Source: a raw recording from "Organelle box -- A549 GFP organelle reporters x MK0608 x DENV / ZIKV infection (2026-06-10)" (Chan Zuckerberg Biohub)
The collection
Live A549 human lung adenocarcinoma cells, each well with one GFP organelle marker and one mCherry virus reporter, were filmed with or without dengue or Zika virus, and with MK-0608 (an inhibitor of viral genome replication) or its solvent DMSO.

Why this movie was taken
It is one field of well 011, uninfected with DMSO, the control without virus or drug; nobody chose it for what it shows. Top left: GFP-SEC61B (endoplasmic reticulum). Top right: label-free phase, one plane, reconstructed from brightfield. Bottom left: mCherry reporter pAL40, a dengue infection sensor; from general knowledge, not the record, such sensors are anchored in the endoplasmic reticulum and move into the nucleus when cut by the viral protease. Bottom right: merge, GFP green, mCherry magenta. Spinning-disk confocal, 0.352 µm per pixel. Only 4 frames, at 0, 6, 12 and 18 h after the first, so cells can move, divide or detach unseen between them. GFP is a maximum projection that may not span the cells' depth. Fluorescence has fixed contrast, gamma 0.7, and can saturate; bleaching, drift and focus are uncorrected.

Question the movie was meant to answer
Without virus or drug, how do the endoplasmic reticulum marker, the sensor's distribution and the cells look over 18 h, and does anything change?

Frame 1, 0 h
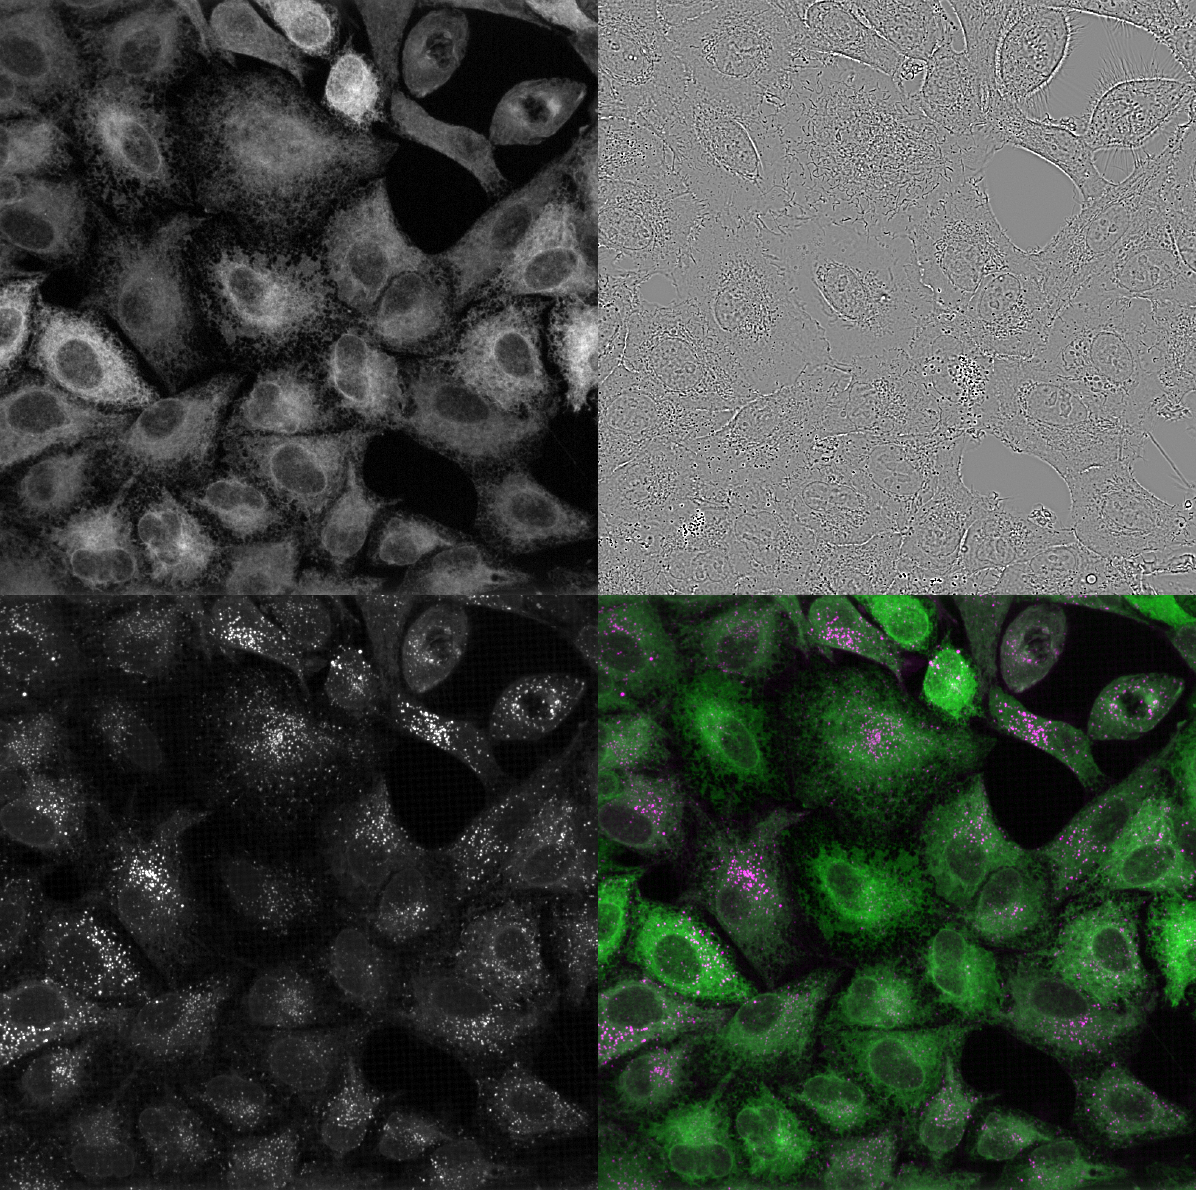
These A549 lung adenocarcinoma cells form a nearly closed sheet, with about a tenth of the ground still bare. SEC61B, a subunit of the translocon that moves new proteins into the endoplasmic reticulum (ER), marks a network continuous with the nuclear envelope. Dengue and Zika replicate on ER membranes, and the sensor is probably tethered there until the viral protease cuts it and lets mCherry enter the nucleus, as in a published ER-anchored dengue reporter [PMC9640912]. With neither virus nor drug, this well tests how stable the ER and the uncut sensor are during ordinary growth.

At the start, most cells are flat and spread, with SEC61B dense around the nucleus, outlining its envelope and thinning into a lacy periphery. Several nuclei are already lobed. SEC61B brightness varies widely between neighbours, probably reflecting expression and cell thickness. The sensor gives a faint cytoplasmic and nuclear-rim signal, and most nuclei are no brighter than their surroundings, so it looks uncut. Its bright puncta, often clustered beside the nucleus, are probably lysosomes or autophagic bodies, because mCherry keeps fluorescing inside lysosomes [PMC3931630]; aggregates are also possible. No marker here decides between these.

Beside the open gaps, two cells hold irregular, ER-poor centres ringed by sensor puncta, and are fringed by fine, retraction-like fibres. They may be in mitosis, with chromosomes excluding the ER. A compact, very bright neighbour still shows an oval nuclear rim, so it is probably an interphase cell with much SEC61B in a small area rather than one in mitosis.

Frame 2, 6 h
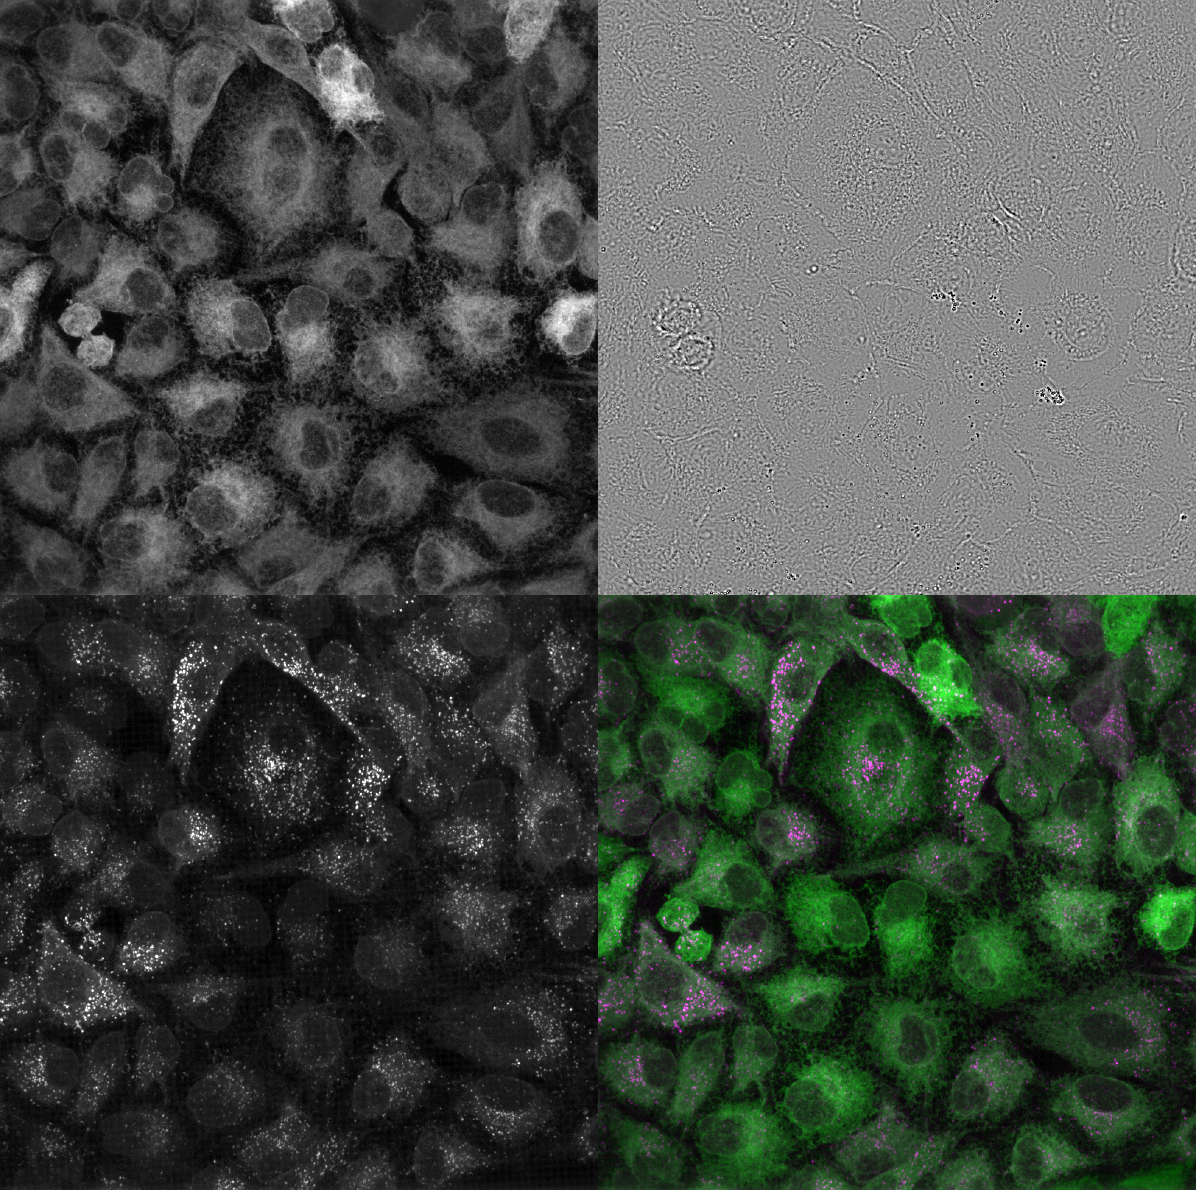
The sheet has closed over its open gaps and become more crowded, as expected of growing A549 cells. Cells now occupy the large bare areas, leaving well under a hundredth of the ground bare, and more, often smaller, SEC61B-outlined nuclei fill the field. Spreading, migration and division could all contribute; six-hour spacing hides their shares.

The two possibly mitotic cells are no longer recognizable, so their outcome is unknown. The compact bright cell probably persisted: a similarly bright cell beside the large flat one now has a spread, ragged ER and a lobed nucleus or two overlapping nuclei. The large flat cell itself seems to hold two nuclei end to end, one clear and one fainter beneath ER, with sensor puncta massed over their junction. Elsewhere, one nucleus carries a bud and a small separate rimmed body, probably a micronucleus, and another cell has three rimmed compartments, so irregular nuclei occur here without virus or drug.

Two small, rounded cells joined by a narrow neck, with condensed SEC61B, no clear nuclear rim and puncta in both, are probably daughters late in division, although dying cells remain possible.

In most cells the ER still forms nuclear rims and lacy peripheries. The sensor stays punctate and cytoplasmic without clear nuclear filling, so crowding and growth have not mimicked protease cleavage. At the upper edge, part of a cell with very little SEC61B shows diffuse sensor and large puncta. Softer phase detail probably reflects focus.

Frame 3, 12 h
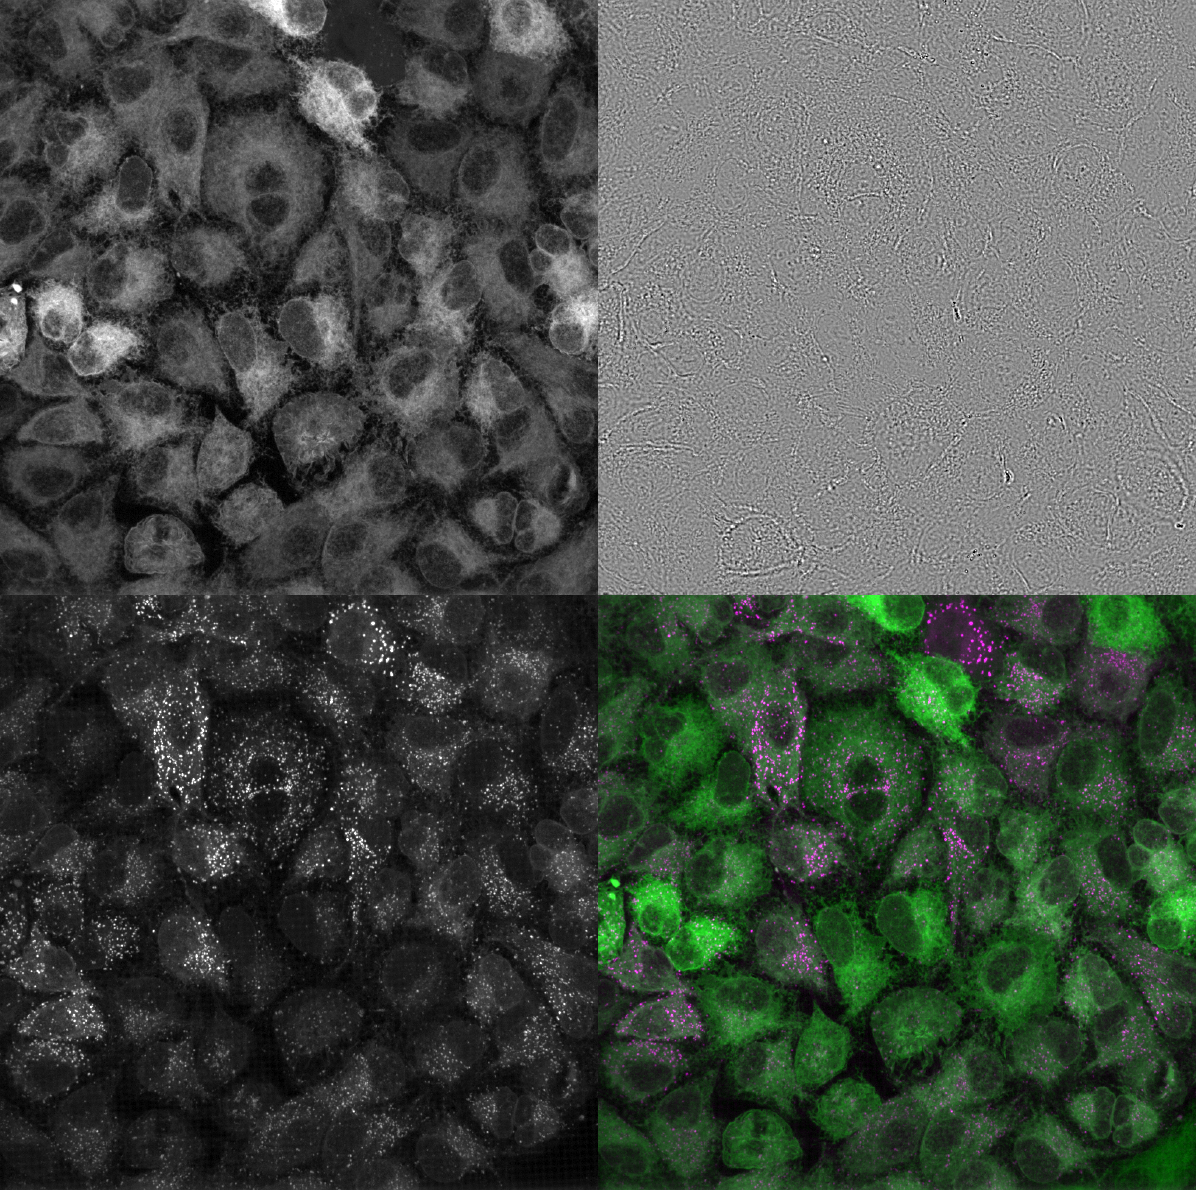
The cells keep dividing as the sheet packs tighter. Where the two small, touching rounded cells lay at 6 h, there are now two bright, spread cells, each with a SEC61B-outlined nucleus. If they are the same pair, they were daughters that re-formed their nuclear envelopes and interphase ER, not dying cells. Toward the lower edge, several rounded cells beside newly opened gaps have lost a clear nuclear rim, and some have dark, ER-free patches at their centres, probably chromosomes in mitosis. Nearby, one cell has an ER-free bar flanked by dense ER, which also fits mitosis. Next to it, two small cells press lobed, rimmed nuclei together with ER massed on their outer sides, so they have probably just divided and rebuilt their envelopes. A very bright cell cut by the left margin, with coarse SEC61B strands and dark ER-free spots, may also be in mitosis, or damaged.

The large flat cell's two nuclei are now clear and apposed, with sensor puncta around and between them. Because two already seemed present at 6 h, it is probably binucleate or has one deeply lobed nucleus, rather than having newly divided its nucleus.

Most sensor remains punctate and cytoplasmic. One cell with almost no SEC61B has diffuse sensor in a round area ringed by large puncta. The signal is strongest to one side, and over the probable nucleus it is only about half as bright, so this is probably strong cytoplasmic expression or background rather than protease cleavage.

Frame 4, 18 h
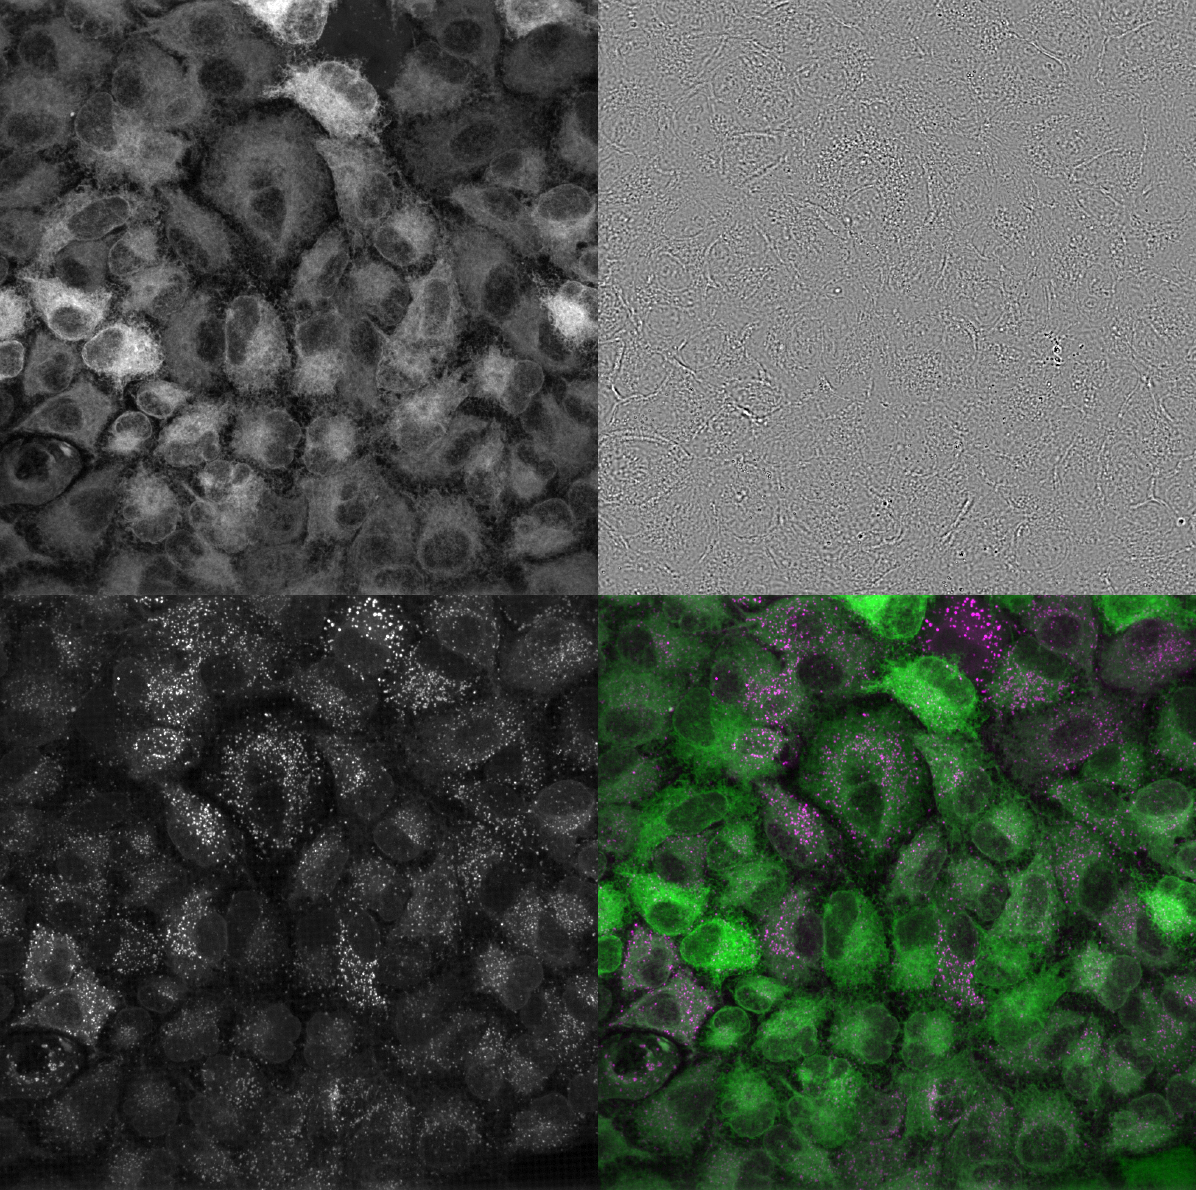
The dividing cells appear to be finishing mitosis and returning to interphase. The rounded cells near the lower edge, which lacked nuclear rims at 12 h, are no longer recognizable. Their area now holds many small cells with SEC61B-outlined nuclei, and its gaps have closed. Two neighbours there have lobed nuclei facing each other and ER massed on their outer sides, so they are probably daughters whose nuclear envelopes re-formed. Another cell nearby contains several nucleus-like compartments, possibly from missegregation or simply from overlap; similar nuclei were present at 6 h. At the left margin, two bright cells, at least one with a complete nuclear rim, lie where the very bright, coarse-stranded cell was, and may be its daughters.

Division probably continues: below them, where a flat cell with an oval nucleus lay at 12 h, a rounded cell has an ER-poor centre with sensor clumps around it. This is probably mitosis, though early death remains possible.

The large flat cell is still undivided and still seems to hold two nuclei, one clear and one partly veiled by ER. Twelve hours without separation weakens late division and favours a binucleate cell or a deeply lobed nucleus.

Elsewhere the ER is still lacy and the sensor mostly punctate and cytoplasmic. The ER-poor cell keeps its large puncta, but its oval nucleus is now plainly darker than its cytoplasm, with about half the sensor signal, so the sensor has not entered the nucleus there either. Over 18 h, growth and division remodel individual cells without evident protease-like sensor release.

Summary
SEC61B sits in the endoplasmic reticulum (ER), which is continuous with the nuclear envelope, so it reports how that membrane is rebuilt as the cells spread and divide. At 0 h the A549 sheet had bare gaps over about a tenth of the field, and most cells showed nuclear rims and lacy peripheral ER. By 6 h cells had filled the gaps, and smaller nuclei crowded the field through some mix of migration, spreading and division. Two small joined cells at 6 h were probably daughters: by 12 h two bright, spread cells with nuclear rims lay there, and two similar cells remained nearby at 18 h. Rounded cells without clear rims at 12 h, some with ER-free centres, were probably mitotic, and a neighbouring pair with facing, rimmed nuclei had probably just divided; by 18 h small interphase cells occupied that area. Another rounded cell at 18 h, where an interphase cell lay at 12 h, suggests that division continued in the crowded sheet. Throughout, the sensor stayed mainly as cytoplasmic puncta, with a faint ER-like background, while individual cells were remodelled beneath a stable overall ER pattern.

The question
The movie answers this largely for the field shown. Across all four frames the ER keeps its nuclear rims and lacy periphery in most cells, and the sensor remains mostly punctate with no widespread nuclear filling. The sensor can report cleavage: in one dengue-infected field of the same experiment, filled nuclei are common by 6 h and predominate by 12 h. Here, what changes is the population: gaps close by 6 h, crowding increases through 18 h, and probable mitoses reorganize the ER in single cells. An ER-poor cell, partly visible at 6 h and fully at 12 and 18 h, has strong diffuse sensor, but its nucleus is about half as bright as the cytoplasm beside it, so it is not a case of nuclear entry. Six-hour spacing prevents lineage tracing and could miss deaths, softer phase after 0 h limits judgement of cell shape, and one field cannot represent the well or show what infection would change.

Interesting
First, the ER-poor cell has unusually large puncta and diffuse sensor. It may have lost or silenced SEC61B while retaining the sensor, or be stressed. Another field of this well also has a patch of SEC61B-poor cells, without clear sensor, so uneven expression of the markers is likely. The contrast with its neighbours is clear; the cause is uncertain. A nuclear stain would show whether automated scoring could mistake it for a positive, and a viability dye would test stress.

Second, the large flat cell appears to hold two apposed nuclei from 6 to 18 h yet stays undivided, and the bright cell beside it keeps a two-lobed or double nucleus over the same time. Both could be binucleate, perhaps after failed cytokinesis, or have one deeply lobed nucleus; lobed and budded nuclei occur elsewhere in the field. DNA staining with z-stacks, filmed every few minutes, would decide.

Third, sensor puncta vary greatly between cells and gather around the ER-poor centres of the probable mitotic cells at both 0 and 18 h. If they are lysosomes, this could affect how daughters share them. The pattern is visible, but puncta identity is a guess; LAMP1 staining and rapid imaging through division would test it.

